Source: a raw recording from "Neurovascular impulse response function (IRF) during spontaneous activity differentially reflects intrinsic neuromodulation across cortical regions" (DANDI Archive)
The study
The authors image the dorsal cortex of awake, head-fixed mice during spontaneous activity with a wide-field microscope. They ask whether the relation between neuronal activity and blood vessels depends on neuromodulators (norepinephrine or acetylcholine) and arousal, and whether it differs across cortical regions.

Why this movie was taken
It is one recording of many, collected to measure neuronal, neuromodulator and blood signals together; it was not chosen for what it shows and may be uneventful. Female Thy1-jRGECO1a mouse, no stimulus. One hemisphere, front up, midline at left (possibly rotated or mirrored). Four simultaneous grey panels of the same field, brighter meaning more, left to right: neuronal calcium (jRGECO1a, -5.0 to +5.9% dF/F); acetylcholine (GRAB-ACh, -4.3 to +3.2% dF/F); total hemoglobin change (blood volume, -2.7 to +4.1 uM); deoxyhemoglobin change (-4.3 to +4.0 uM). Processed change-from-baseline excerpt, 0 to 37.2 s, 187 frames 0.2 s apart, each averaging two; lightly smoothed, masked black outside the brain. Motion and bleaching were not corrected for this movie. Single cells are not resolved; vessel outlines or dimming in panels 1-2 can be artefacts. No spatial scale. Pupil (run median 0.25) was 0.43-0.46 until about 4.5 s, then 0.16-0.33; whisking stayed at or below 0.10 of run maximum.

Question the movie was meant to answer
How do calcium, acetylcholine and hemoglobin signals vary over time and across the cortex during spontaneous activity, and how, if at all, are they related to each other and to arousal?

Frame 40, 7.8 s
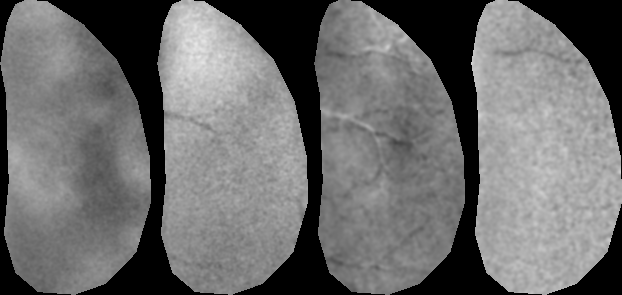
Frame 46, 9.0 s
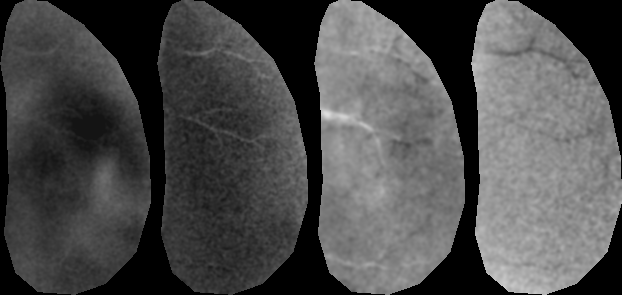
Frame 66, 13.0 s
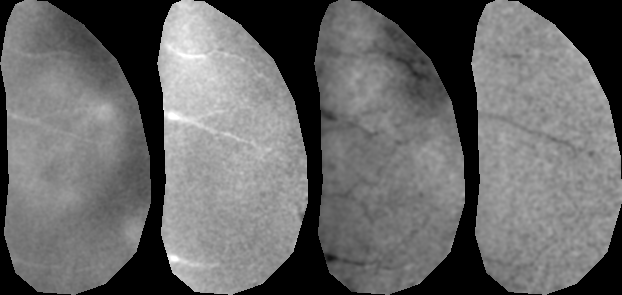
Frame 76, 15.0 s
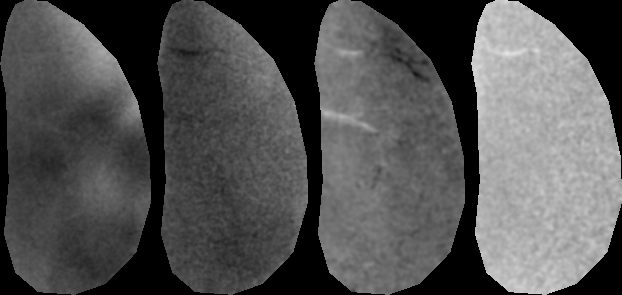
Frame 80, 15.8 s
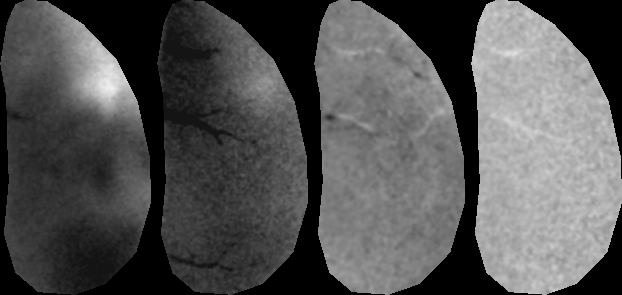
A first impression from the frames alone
Recurrent joint jumps: acetylcholine rises, local bursts stop, medial cortex recovers and veins lose blood within one 0.2 s step, with the pupil small. Seen: at about 7.8, 12.8, 16.0, 18.6, 21.8, 24.0, 30.2, 33.0 and 35.6 s GRAB-ACh moves from well below to around or above baseline, strongly segregated calcium is replaced by a flatter pattern, deoxyhemoglobin steps down and, in most events, the venous trees darken in blood volume. The 7.8 s event has almost no blood loss, so absorption cannot explain all of the rise. According to the notes, whisking is slightly raised around eight of nine events. Inference: these are micro-arousals that the pupil misses, each with a small movement or breath. The main alternative is a shared optical or motion error, or a short recording gap, because all channels step together.

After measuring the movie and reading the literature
Acetylcholine jumps with brief vein emptying
In a quiet mouse with a small pupil, the acetylcholine signal jumped across one hemisphere nine times in 28 seconds, and eight of the nine jumps came with a split-second loss of blood from surface veins, which fits tiny twitches or arousals but was not tested against movement directly.

Untested first: movement, breathing, sleep state and frame timing could not be checked at event resolution, and no non-binding sensor control exists here. The cause is therefore inference.

What is seen: in a low-arousal stretch (small pupil, low acetylcholine) the acetylcholine signal steps up 1.5-2.8% in 9 of 9 listed events, most strongly frontomedially. Medial calcium rises in 9 of 9, beyond ordinary fluctuation in 8. In 8 of 9 the veins lose blood volume, -1.15 to -1.80 uM against an ordinary 5th percentile of -0.41, and half of it returns within 0.2-0.6 s in all eight; at 7.8 s they gain blood instead. Deoxyhemoglobin drops in the same eight. The reader's 'bursts stop' does not hold as a rule: only 2 of 9 events show an extreme one-step flattening, and lateral calcium falls clearly in 5 of 9.

Optical explanations for the acetylcholine step are poor: ordinary haemoglobin changes predict at most 0.14%, and calcium falls at two events. The vein dip is vessel-shaped in 8 of 9 and edge-shaped in none, though deoxyhemoglobin shows a slight edge component in about 4 of 9, and oxyhemoglobin rises implausibly fast in the same step. Slight motion is thus likely, and axial motion is open. A gap is disfavoured by the quick vein return, but three deoxyhemoglobin dips did not return and three acetylcholine rises did not decay within 1.2 s.

Movement: bins with events have more whisking (p 0.006), but peak step against whisking over all bins is weak (rho 0.34, p 0.10) and peaks at the wrong shift. Across recordings, acetylcholine level follows whisking in 5 of 5 with behaviour. Twitches or micro-arousals remain the best account, about 65%. Published work supports the parts: twitch-locked acetylcholine with GFP controls (PMC13251989), whole-body twitches with brief whisks (PMC13326863), vein blood loss at movement onset (PMC11931294).

Repeat: the acetylcholine-plus-vein event recurs in 1 of 5 other movies (5 of 8 events, same mouse), with 0 of 5 in a third run of that mouse and 1 of 25 in three other animals. It is a property of one animal in some periods, not a general rule. The source paper was not found; its record does not mention it. What is left as new is seeing the known parts together at single events.

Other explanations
1. Brain or image motion: partial contributor to the Hb steps about 30%, whole story about 8%. For: signed HbR gradient terms (-3 to -6 robust units in seven events; ACh -3 to -4 in six) and HbR gradient R2 in about 4 of 9. Against: HbT and ACh gradient R2 not raised in 9 of 9. Axial motion or defocus gives vessel-shaped change and is not excluded. Pixels only show change-from-baseline, so absolute shifts could not be measured.
2. Recording gap: about 4%. Against: no duplicates; vein dip half-returned in 1-3 frames in 8 of 8; vascular fine pattern at 7.8 s carries on unchanged (0.64 against median 0.63). For: the other seven printed steps have low pattern correlation (0.23-0.43), and HbR fails to return in 3 of 8. Timestamps untested.
3. Hb absorption leaking into ACh: under 5%. Predicted at most 0.14%; 7.8 s has the wrong sign. Vessel outlines remain in the ACh panel, so local correction is imperfect.
4. jRGECO1a crosstalk: under 5%. 3-9% in the instrument paper; calcium fell while ACh rose at 30.2 and 35.6 s; calcium plus Hb predict at most 0.46%.
5. Breathing effort as the source of the vein dip: about 15%; untested.
6. Non-specific green fluorescence change with movement: about 5%; no mutant sensor here.

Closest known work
Nearest for ACh: PMC13251989 (opened). Same: brief facial twitches, sharp GRAB-ACh rise, larger in prefrontal than auditory cortex, absent with GFP and at 405 nm. Differs: fibre photometry, no calcium maps, no blood.
Nearest for veins: PMC11931294 (opened). Same: fast early HbT decrease in large draining veins, then increase. Differs: treadmill locomotion, no ACh or neuronal signal, slower averages; pressure not measured there either.
PMC13326863 (opened): whisk twitches with whole-body twitches and small pupil dilation (5% against 27% for locomotion). No ACh sensor, no blood.
PMC10238096 (opened): cholinergic axons at whisker twitches, with mCherry and bleb controls. No blood.
PMC8802326 (opened): even twitches drive haemodynamic signals; still mice can fall asleep.
PMC11177117 (passages opened): same sensors and instrument.
PMC7758068 (abstract only): NREM blood volume.
Left as new: ACh, calcium and a sub-second vein dip seen together at single events, in one mouse.

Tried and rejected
Rejected by measurement: calcium flattening as a regular part of the event (2 of 9 one-step here, 5 of 38 elsewhere); vein emptying as an obligatory partner of ACh (absent at 7.8 s, and in 32 of 38 other-movie events); lateral motion as the source of the HbT and ACh patterns (0 of 9); absorption and crosstalk as source of the ACh jump.
Data handling: each movie frame averages two 10 Hz frames, so 'within one 0.2 s step' sets only an upper limit, onset order cannot be read and onsets can split across two frames (as at 12.8-13.0 s). Averaging cannot create opposite steps in separate channels. The clip was picked by others for variable pupil, and events were picked for large ACh steps, so their rate and size are not representative. HbT dips are clipped at the display floor (12% of pixels at 24.0 s), so depth is underestimated. ACh and Hb come from processed movies that share the reflectance frames used for correction, so a shared processing error is possible though not of the size needed.
Corrected from the earlier draft: a check vessel masks overlapped with events, so a check redid them from non-event frames (result unchanged, 8 of 9); the earlier claim that ACh decays from every step is narrowed to 6 of 9. Checks ended in script errors and were rerun as 18 and 19.

